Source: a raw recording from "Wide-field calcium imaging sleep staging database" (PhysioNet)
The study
A collection of widefield GCaMP recordings from 12 mice at 16.81 Hz, in 10 s epochs that the authors scored as wake, NREM sleep, REM sleep or artefact. It pairs cortical calcium images with sleep-state scores.

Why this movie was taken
It is one minute from one of many recordings, and may be uneventful. The minute was picked to include a change of scored state if there was one; here the authors scored all six 10 s epochs as awake. It shows live GCaMP (calcium indicator) signal over the whole dorsal cortex of mouse Ms11, in one panel; the front of the brain appears to be up. Single cells are not resolved. Mid-grey is baseline, white +2.3%, black -2.3%; outside the brain is black. One contrast is used throughout. The whole-brain mean appears to have been removed, so shared slow waves are hidden and regions can look opposed. The 504 frames cover 0 to 60 s, each the mean of 2 recorded frames (about 0.12 s per frame), enlarged 4-fold; the file check found only about 252 distinct frames. Scale, GCaMP variant and genotype are not given, and no stimulus is mentioned.

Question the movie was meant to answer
How does the calcium signal vary across the dorsal cortex and over time during this minute, relative to the brain-wide mean?

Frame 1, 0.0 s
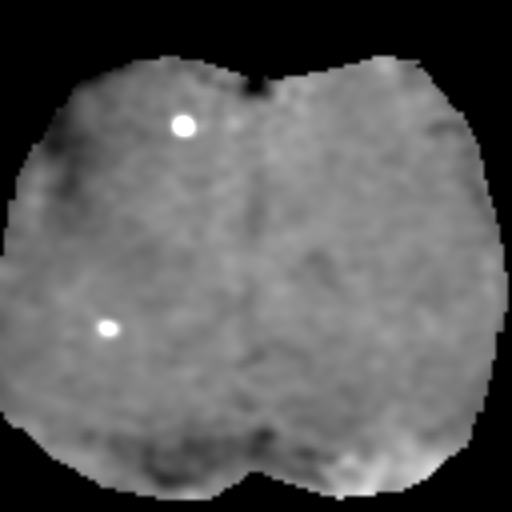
The dorsal cortex of an awake mouse is being filmed as two hemispheres meeting at the midline, with frontal and motor areas toward the nose, somatosensory areas behind and lateral to them, and visual and retrosplenial areas toward the back. When neurons fire, calcium enters through voltage-gated channels and synaptic receptors and binds GCaMP, which brightens. Each pixel pools many cell bodies, dendrites and axons, so it reports local population activity, smoothed by the indicator's decay. In other widefield work, callosal and thalamic connections make matching areas of the two hemispheres rise and fall together, and wakefulness replaces the large slow waves of NREM sleep with smaller, more regional patterns. With the brain-wide mean apparently removed, this minute tests which areas depart from the rest.

At this instant the areas differ little: most of both hemispheres sits near baseline with fine mottling, and no mirrored pair of regions stands out. The stronger departures lie along the edges, low near the posterior midline and one anterolateral margin, high at the opposite posterolateral margin. Their one-sidedness and closeness to large vessels probably reflect blood absorption or movement as much as neurons. The two compact, saturated spots in one hemisphere lack mirror partners and are too sharply bounded for a cortical area response, so they are probably not neural.

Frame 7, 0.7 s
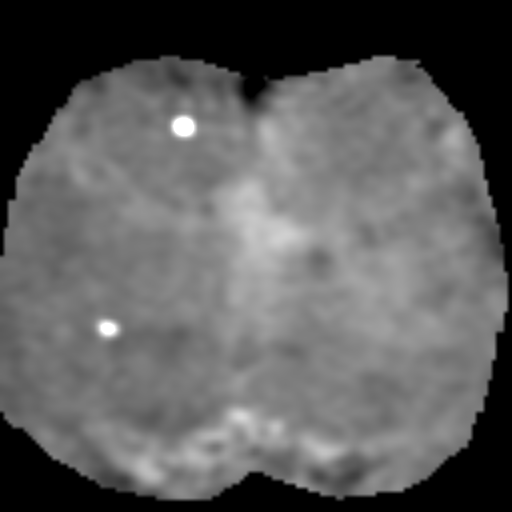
Medial cortex and the sagittal midline become brighter than the rest of the brain, probably as much through blood or displaced tissue as through firing. Nothing stands out there through 0.4 s, but by 0.6 s the narrow midline, probably the superior sagittal sinus, has swung from about 0.4% below baseline to 1% above it. The rise peaks on that line and falls off through probable secondary motor and cingulate cortex, more strongly in one hemisphere (about 0.5% against 0.25%), with a weaker tail toward retrosplenial cortex. In other mice, even an activity-independent fluorescent protein brightens by about 1% as running starts, probably because blood absorbs less light [PMC12119086]. Medial motor areas also often activate around movement or arousal, so some firing beside the sinus is plausible, but no behaviour is available here. The slight dimming of one lateral cortex may only reflect subtraction of the mean.

The posterior margin swings from low to high, to strongly low and partly back within fractions of a second. GCaMP usually decays too slowly for such sharp reversals, which strengthens the earlier suspicion of vessel pulsation or brain movement beside the large posterior sinuses.

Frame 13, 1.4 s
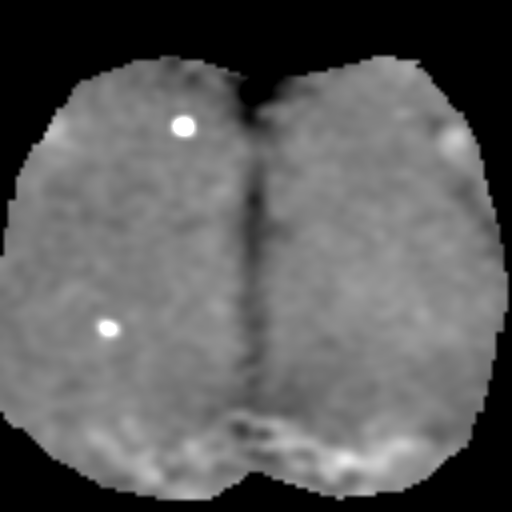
The midline brightening collapses and reverses, probably as the superior sagittal sinus refills or shifts back. It falls from about 0.85% to 0.15% above baseline between 0.8 and 1.0 s, too fast for ordinary GCaMP decay, then darkens along most of its length to about 1% below baseline by 1.4 s. The flanking motor and cingulate signal falls with it, though less steeply, so any firing there was brief. More blood absorption or slight brain movement could darken the midline, but so could a shared cortical rise: subtracting that rise would push neuron-poor tissue below baseline while both hemispheres look flat. The movie cannot separate these.

Probable orofacial sensorimotor cortex meanwhile brightens at matching anterolateral places in both hemispheres at 0.8 s. One patch stays raised through 1.4 s while its partner fades and returns. The mirrored onset fits a brief bilateral burst, perhaps with face movement, but both patches lie near the edge, where brain movement could also brighten them. A faint rise also lingers in lateral, probably somatosensory or parietal, cortex of one hemisphere, fading toward 1.4 s.

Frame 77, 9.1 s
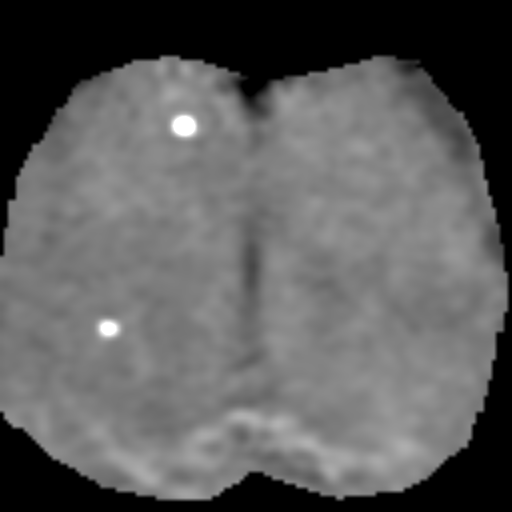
Central cortex on both sides, probably hindlimb and trunk somatosensory cortex bordering parietal cortex, rises and then drops below the rest of the brain. The rise peaks near 4.0 s, at about 0.25% in one hemisphere and 0.5% in the other; mirrored low patches are deepest at about 6.3 s and nearly gone by 9.1 s. A dip some two seconds after a rise, in the same places, fits local blood volume increasing after firing and absorbing fluorescence, and whether this was corrected is not stated. Reduced firing, or a rise in neighbouring areas, remains possible.

Probable orofacial cortex brightens sharply at one anterolateral edge at 1.9 s, while its weaker partner opposite is just fading. The dark midline is deepest at 1.6 s and stays near 1% below baseline until about 4.2 s, then lightens by half within about a quarter of a second as the posterior margin of one hemisphere flips from bright to dark. That paired jump favours a brain shift or venous pressure change. One anterolateral margin darkens to about 3.5 s, then brightens slowly to 6.6 s and fades, perhaps with blood volume or gradual repositioning.

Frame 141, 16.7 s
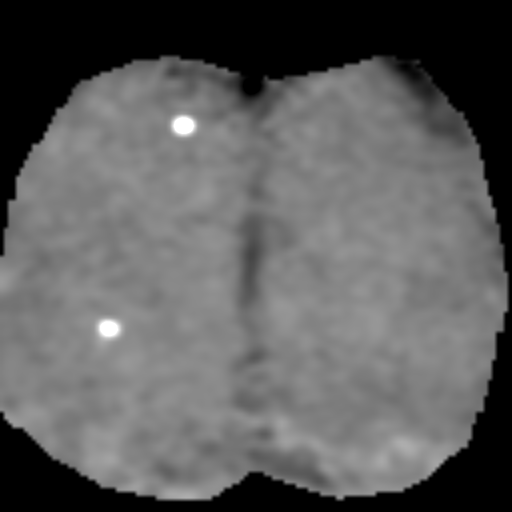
Probable frontal or orofacial sensorimotor cortex brightens twice at the anterolateral edge of one hemisphere. The first patch appears at 11.3 s, peaks at 11.5 s at about 1% and is gone by 12 s; the second peaks at 16.2 s and is nearly gone by 16.7 s. Each fades inward, and at each peak the dark margin opposite lightens by about half a percent, a weak partner. Brief bilateral firing is possible, perhaps around face or mouth movement. However, just before the second patch the posterior margin of one hemisphere drops by about 1% for a quarter of a second, then the other side flickers bright and the midline darkens. Such a jump beside the venous sinuses favours movement, which may accompany the firing or produce the edge patches by itself.

Central, probably somatosensory, cortex rises slowly on both sides from about 12 s, reaches about 0.25 to 0.35% by 14.5 s, and has largely faded by 16.7 s. The mirrored rise, where a dip appeared earlier, suggests that this bilateral region varies together, although mean subtraction cannot show whether it gained activity or its surroundings lost it.

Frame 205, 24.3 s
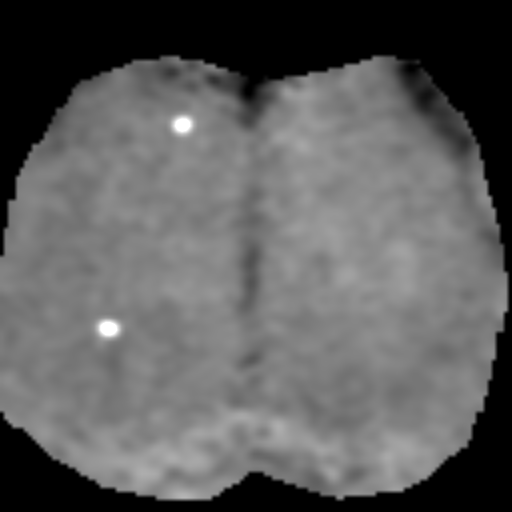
Probable frontal or orofacial sensorimotor cortex brightens again in the same hemisphere, about four seconds after its rise at 16.2 s. The patch is absent at 19.2 s, rises from about 20.0 s, exceeds the top of the scale at its edge by 20.4 s, fades inward, loses half its height in about 0.7 s and has largely faded by 21.8 s. A compact spot at a roughly matching place opposite rises in the same step and fades sooner. The shared onset and smooth decay strengthen the case for a brief bilateral burst, perhaps with a face or mouth movement. However, the posterior margin of one hemisphere drops abruptly at the same moment, and a smaller pairing of posterior drop and edge brightening occurs at 17.1 to 17.3 s. Movement therefore accompanies these patches and could cause part of them.

Central somatosensory cortex rises slightly from 19.7 to 20.2 s, more in one hemisphere. The posterior margin becomes more evenly raised on both sides of the midline by 24.3 s. Visual cortex could contribute, but the irregular, vessel-like texture beside the venous sinuses points at least partly to blood.

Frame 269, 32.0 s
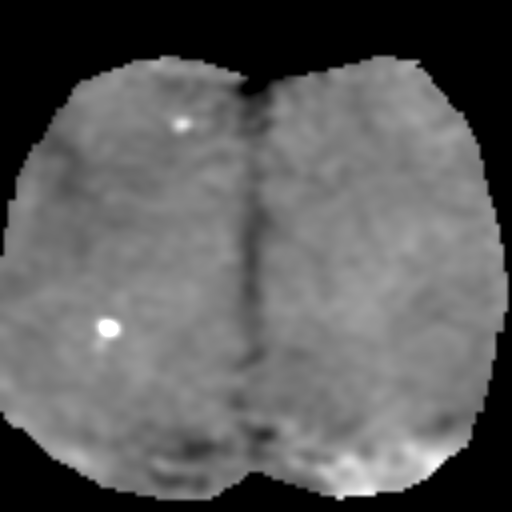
The brain or its veins shift abruptly from 28.0 s, and probable orofacial sensorimotor cortex then brightens on both sides. The posterior margin flips between dark and bright several times to 29.2 s, too fast for neuronal calcium. As it last falls on one side, the familiar anterolateral patch rises, peaks between 29.3 and 29.9 s and is nearly gone by 30.7 s, with a shorter-lived partner opposite that peaks at 29.3 s. A weaker pair also appears near 25.3 s, again about four to five seconds after the previous rise. Brief bilateral firing linked to face movement is plausible, but the patches keep appearing beside mechanical or venous jumps.

The dark anterolateral margin lifts from 29.1 s and is still gone at 32.0 s. From about 31.3 s the posterior margin turns high on one side, with bright and dark bands along probable vessels on the other, and the midline darkens, from blood or another shift. The anterior compact spot shrinks in steps while the posterior one does not. Together these suggest that the brain shifted slightly or the lighting changed, perhaps as the mouse moved.

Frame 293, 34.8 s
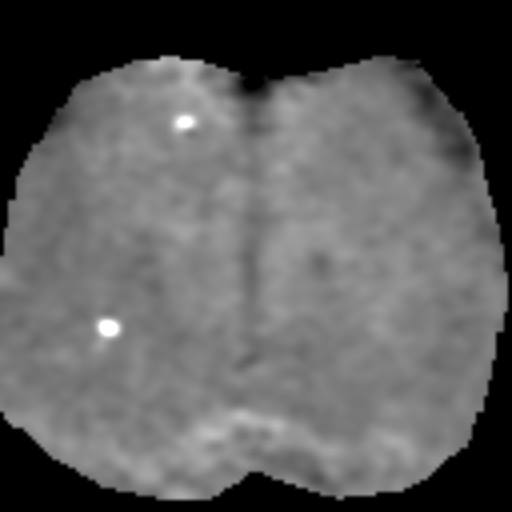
The brain and its vessels settle after one last probable shift, and the cortex returns to small, regional differences. The posterior margin swings from bright to black on one side at about 32.1 s and recovers by 32.4 s, too fast for ordinary GCaMP decay; a nearly fixed, vessel-like banding then persists beside the venous sinuses. With the anterior compact spot regaining its size in a single step by 33.3 s, this supports tissue movement or a lighting change.

The anterolateral margin darkens more slowly, progressively from about 32 s to its strongest at 34.8 s, with a weaker counterpart opposite. Its return over several seconds could reflect blood volume or gradual repositioning; reduced firing cannot be excluded.

By 34.4 to 34.8 s, medial frontal and central cortex sits slightly above lateral cortex on both sides, perhaps a weak rise in probable motor and medial somatosensory activity. Meanwhile, the midline stays dark to about 33.9 s, then fades. Less blood absorption along the probable sagittal sinus could explain the fading, but a falling brain-wide mean could contribute to both changes.

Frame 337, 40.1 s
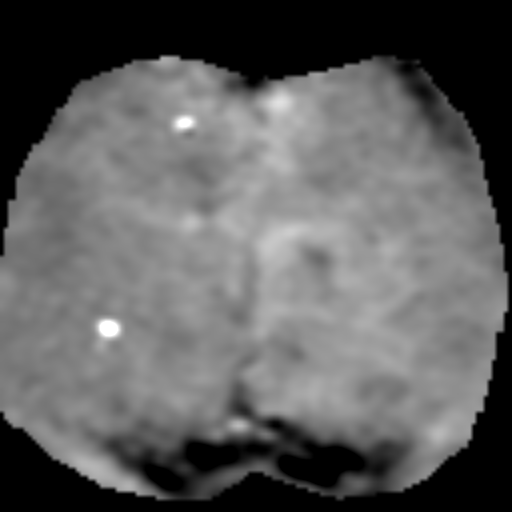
The brain probably moves, or its large posterior veins suddenly fill, ending several quiet seconds in which the cortex stays near the mean and only the midline, probably the sagittal sinus, remains dark. The posterior margin falls first on one side, just before 40.0 s, and is below the scale on both sides by 40.1 s. A drop this large and fast beside the venous sinuses is not a plausible local loss of firing. Vessel-like dark branches also stand out in one hemisphere, while both compact spots stay put. If those spots sit on the skull or window, the brain may have shifted beneath it; in other mice, running, chewing and licking all move the brain relative to the skull [PMC12119086].

Medial frontal cortex rises along the midline, more in one hemisphere, perhaps through motor or arousal-related firing, though mean subtraction would lift other areas as the posterior margin falls. A similar pairing of posterior drop and medial rise occurred near 0.5 s, which favours a shared mechanical or vascular origin for at least part of both.

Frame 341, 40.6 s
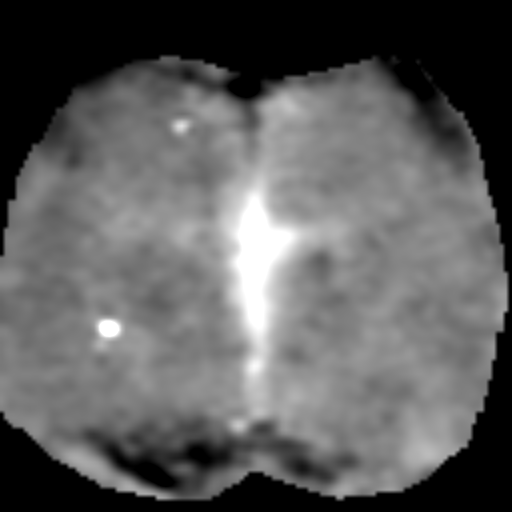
The superior sagittal sinus, or the tissue just around it, probably loses absorbing blood or shifts as the disturbance spreads from the posterior veins. Around this former dark line, a weak midline rise with faint arms into both hemispheres appears by 40.2 s, holds at 40.3 s, then exceeds the scale by 40.4 s and extends backward by 40.6 s. Its narrow, tapering core and vein-like spur into one hemisphere suit vascular anatomy better than a cortical area. In other mice, body movement can raise intracranial pressure and squeeze veins, which would brighten them.

Bilateral firing in medial motor, hindlimb or retrosplenial cortex could add to the broader shoulders and arms, and a fast GCaMP could rise this quickly.

The posterior margin lightens, darkens and lightens again within half a second, too fast for neural GCaMP signals. The anterior compact spot also shrinks and dims while the posterior one holds, so my guess that both are fixed to skull or window is weaker for the anterior one.

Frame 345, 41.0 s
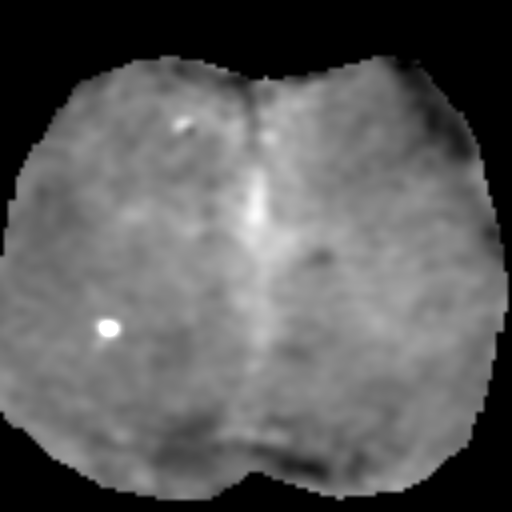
The brain and its venous sinuses probably keep shifting or pulsing rather than settling smoothly. The midline brightening falls sharply from 40.6 to 40.7 s, partly recovers at 40.8 s, nearly vanishes at 40.9 s and returns, mainly in its anterior half, at 41.0 s. Local GCaMP decay is unlikely to follow such reversals, so the neural contribution I allowed to this midline signal now looks smaller, though activity in adjacent medial cortex cannot be excluded.

The posterior venous margin also reverses. Its dark bands give way at 40.9 s to a thin, bright arch that probably traces a vein edge, and partial darkening returns by 41.0 s. The anterior compact spot gains a dark neighbour, as expected if a fixed-contrast structure is displaced, while the posterior spot stays put. Non-uniform tissue movement fits best; breathing or undersampled heartbeat could drive the alternation. The weak, changing differences across lateral cortex are therefore poor evidence of firing here.

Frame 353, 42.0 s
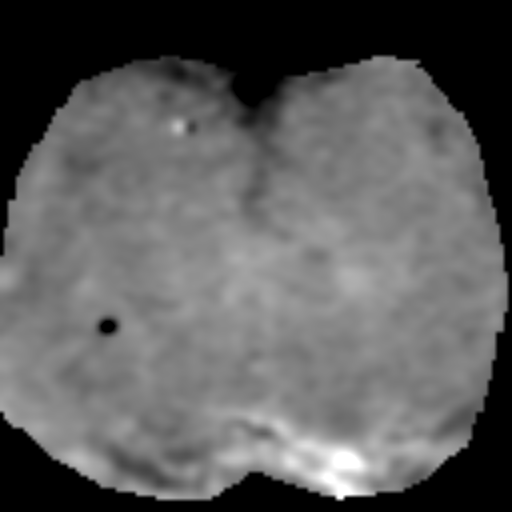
The brain and its veins probably undergo another abrupt shift, after further rapid reversals in which one lateral area also brightens. In the hemisphere that brightened earlier, probable orofacial sensorimotor cortex rises by 41.4 s, is raised at 41.6 and 41.9 s but weaker between them, and disappears by 42.0 s. The patch lies inside the margin, so a local firing burst is plausible, perhaps with face movement. However, it has no clear mirror partner, and its flicker and end are faster than ordinary GCaMP decay. Central cortex is also somewhat raised on both sides from about 41.1 s, but the strongly dark posterior margin could produce part of that through mean subtraction.

The midline rise vanishes by 42.0 s, tissue at the frontal midline turns black, and the posterior venous margin flips from dark to strongly bright on one side in the same step. Such simultaneous reversals favour movement or venous pressure change over neurons. The opposite dark anterolateral margin lifts more gradually, from about 41.4 s.

The posterior compact spot falls from above to below the scale between 41.0 and 41.3 s without moving, strengthening the non-neural reading. My contrast between a changing anterior and a steady posterior spot therefore holds only for position, not brightness.

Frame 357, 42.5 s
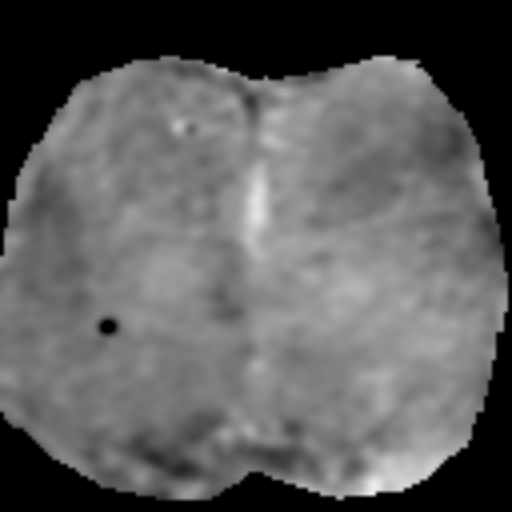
Central cortex on both sides, probably hindlimb and trunk somatosensory cortex, now gives a more neuron-like signal while the brain and its veins keep shifting. A faint rise, clearer in one hemisphere at 42.0 s, builds into loosely mirrored patches by 42.2 s. They persist at 42.3 s and have only weakened by 42.5 s, although the posterior venous margin changes abruptly over the same steps. This gradual course fits bilateral firing, perhaps with body movement. Anterolateral cortex drops on one side from 42.1 s and more clearly on both by 42.5 s, so reduced lateral activity, blood or mean subtraction could exaggerate the contrast.

The probable sagittal sinus darkens along most of its length by 42.2 s, then its anterior part turns bright between 42.3 and 42.5 s. The sharp, vessel-like posterior dark segment vanishes by 42.3 s, when a bright patch appears beside it, and this too has largely darkened by 42.5 s. Such reversals again favour vein displacement or pressure-driven blood changes over neuronal calcium.

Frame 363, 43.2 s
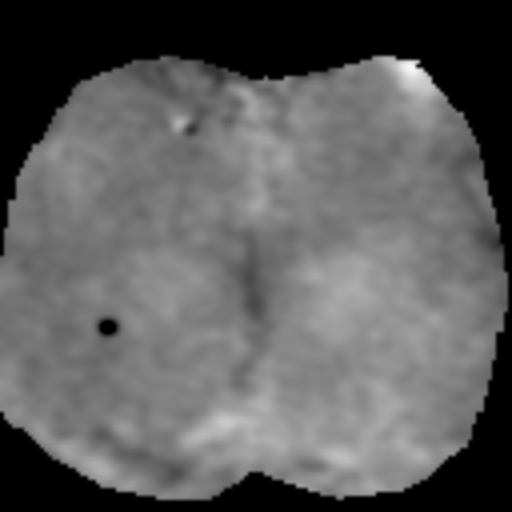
Central cortex on both sides, probably hindlimb and trunk somatosensory cortex, continues its bilateral response while the brain and its veins begin to settle. The paired patches strengthen again at 42.6 s, more in one hemisphere, then broaden and fade gradually through 43.2 s. Their weakening at 42.5 s was therefore a brief dip, probably from the concurrent disturbance, rather than the start of decay as I implied. The slow fade fits calcium clearance and GCaMP unbinding as firing declines, perhaps after body movement, although mean subtraction and blood could still shape it.

The anterior midline brightening drops abruptly by 42.6 s and lingers weakly, while the posterior midline darkens progressively to 43.1 s along a narrow, slightly bent line. This probably marks the sagittal sinus refilling or returning to position. The posterior venous margin is strongly dark on one side until 42.8 s, then largely clears by 43.1 s, consistent with venous or mechanical recovery. However, the frontal edge of one hemisphere brightens to saturation by 43.2 s without a mirror partner, so residual movement remains likely there.

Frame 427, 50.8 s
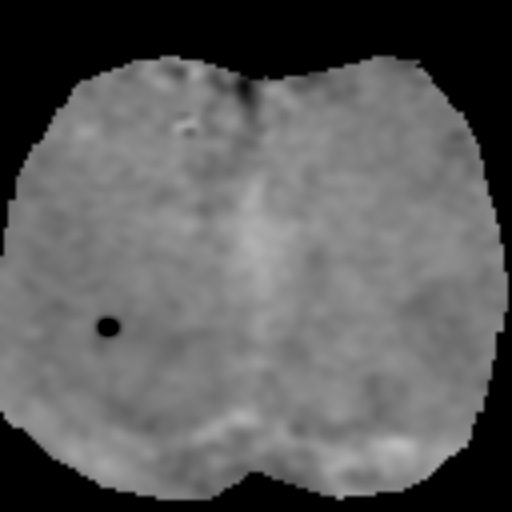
The central somatosensory response ends and slightly overshoots. Its paired patches weaken by 44.5 s, more slowly in one hemisphere, and are nearly gone by about 46 s, after which the same cortex sits a little below the mean to about 49 s. The slow fade outlasts a typical GCaMP decay from one brief burst, so firing probably tapered off, and the late dip would fit blood volume rising afterwards.

The midline brightens weakly instead, with faint arms by about 45 to 46 s, and grows to a broad band by 49.5 to 50.8 s. The band has the same core and arms as the bright midline near 40.4 s, so falling blood absorption along the probable sagittal sinus explains it at least as well as medial motor or retrosplenial firing. The frontal midline becomes dark, perhaps from local venous filling or displacement.

Probable orofacial cortex brightens on both sides at 43.7 s, strongly in one hemisphere, and again from 46.4 s. The second pair starts together, but one patch fades within half a second and its margin turns dark, while the other lasts past 47 s. That pairing favours brief bilateral firing; the slow brightening of one margin near 49.5 s has no partner and suggests drift or blood.

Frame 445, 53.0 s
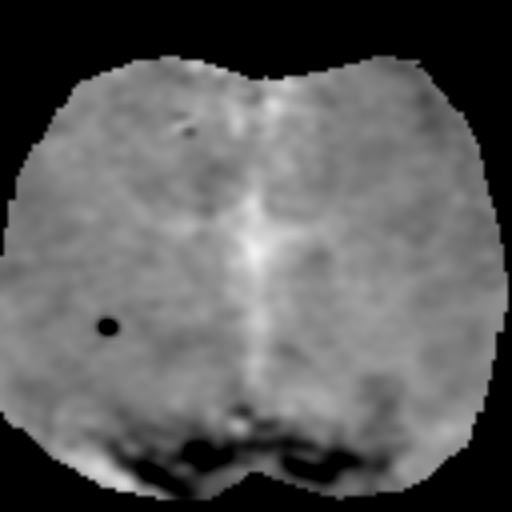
The brain and its large veins probably undergo another abrupt shift or pressure change, after about two quiet seconds in which the cortex stays near the mean and the weak midline rise persists. Between 52.7 and 53.0 s the posterior venous margin falls below the scale on both sides, the midline brightens along most of its length with short arms into both hemispheres, and the dark frontal midline turns bright.

This combination closely matches the disturbance near 40 s, area by area, suggesting a repeated mechanical or vascular event, perhaps a body movement that squeezes veins and displaces the brain. The arms return at nearly the same place, which fits fixed vessels around the sagittal sinus, although bilateral medial motor or hindlimb firing could also repeat, and mean subtraction would exaggerate any rise. The frontal midline's rapid reversal, in step with the posterior margin, favours displacement or sudden pressure change over slow local venous filling there.

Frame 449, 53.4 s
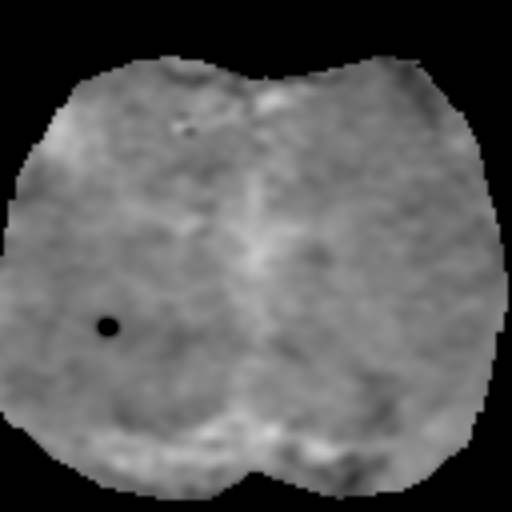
The second disturbance reverses, probably as the large veins refill or the brain moves back after a pressure change. The midline, probably the superior sagittal sinus and tissue beside it, brightens past the scale at 53.2 s, drops at 53.3 s and is weak by 53.4 s, a collapse faster than ordinary GCaMP decay. The posterior venous margin is already lightening by 53.2 s, so mean subtraction of its darkness cannot explain the midline peak. A bright arch then replaces most of it by 53.3 s, much as near 40.9 s, which supports a repeated vascular or mechanical event. The thin, curved arm in one hemisphere outlasts the midline peak, fitting a vein draining toward the sinus, though medial cortical firing could add to the broader glow.

Frontal midline tissue turns black by 53.3 s and recovers by 53.4 s, again favouring displacement.

Probable orofacial sensorimotor cortex brightens abruptly at 53.4 s in the hemisphere that did so before, with a faint spot opposite. Face-related firing is possible, but its timing and edge position leave movement equally likely.

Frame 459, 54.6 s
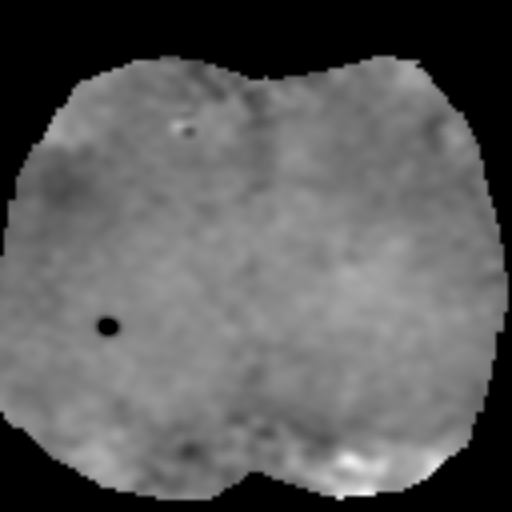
The large veins or brain rebound once more, so the reversal I described at 53.4 s was only a brief dip. The midline and its arms brighten strongly again by 53.7 s while the posterior venous margin turns black on one side. From 53.8 to 54.4 s the midline broadens and fades smoothly, slowly enough for a fast GCaMP, so medial motor or hindlimb firing may contribute. The posterior margin still flips from dark on both sides at 54.3 s to bright on one side at 54.4 s, as expected from movement or venous pressure.

Probable orofacial cortex stays raised to 54.0 s, then falls, leaving a low patch by 54.6 s; its opposite spot outlasts it, weakening the case for one shared burst.

Central, probably hindlimb and trunk somatosensory, cortex rises faintly on both sides by 54.6 s, more in one hemisphere. A similar rise followed the first disturbance by about two seconds, perhaps body-movement feedback, though falling frontal and lateral signal could exaggerate it.

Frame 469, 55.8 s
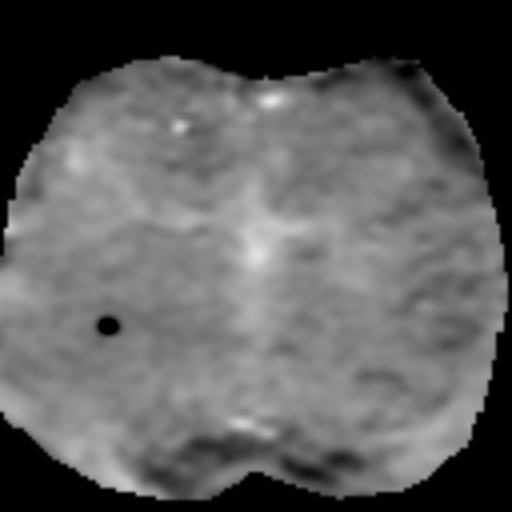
The brain probably swings between two positions, or its venous pressure reverses, in a third disturbance. At 54.9 to 55.0 s the probable sagittal sinus darkens while the posterior margin brightens past the scale, mainly on one side. By 55.5 s the posterior margin is black, and by 55.6 s the midline and its arms are bright. A small kinked segment where the sinus meets the posterior veins inverts in place, from dark to bright, as expected when a fixed vessel edge shifts one way and then the other. By 55.8 s fine streaks also cross lateral cortex in one hemisphere, probably displaced surface vessels. Both observations favour displacement over the simple vein refilling I suggested at 53.4 s, although blood volume may change too.

The central somatosensory rise is bilateral to about 55.2 s. It is lost in one hemisphere by 55.6 s but stays faintly raised in the other, beneath the disturbance. It is weaker than after the first disturbance, so it gives only modest support for repeated body-movement feedback. Probable orofacial cortex stays low, unevenly, to 55.2 s, then recovers as the opposite margin darkens, again consistent with a shift or tilt.

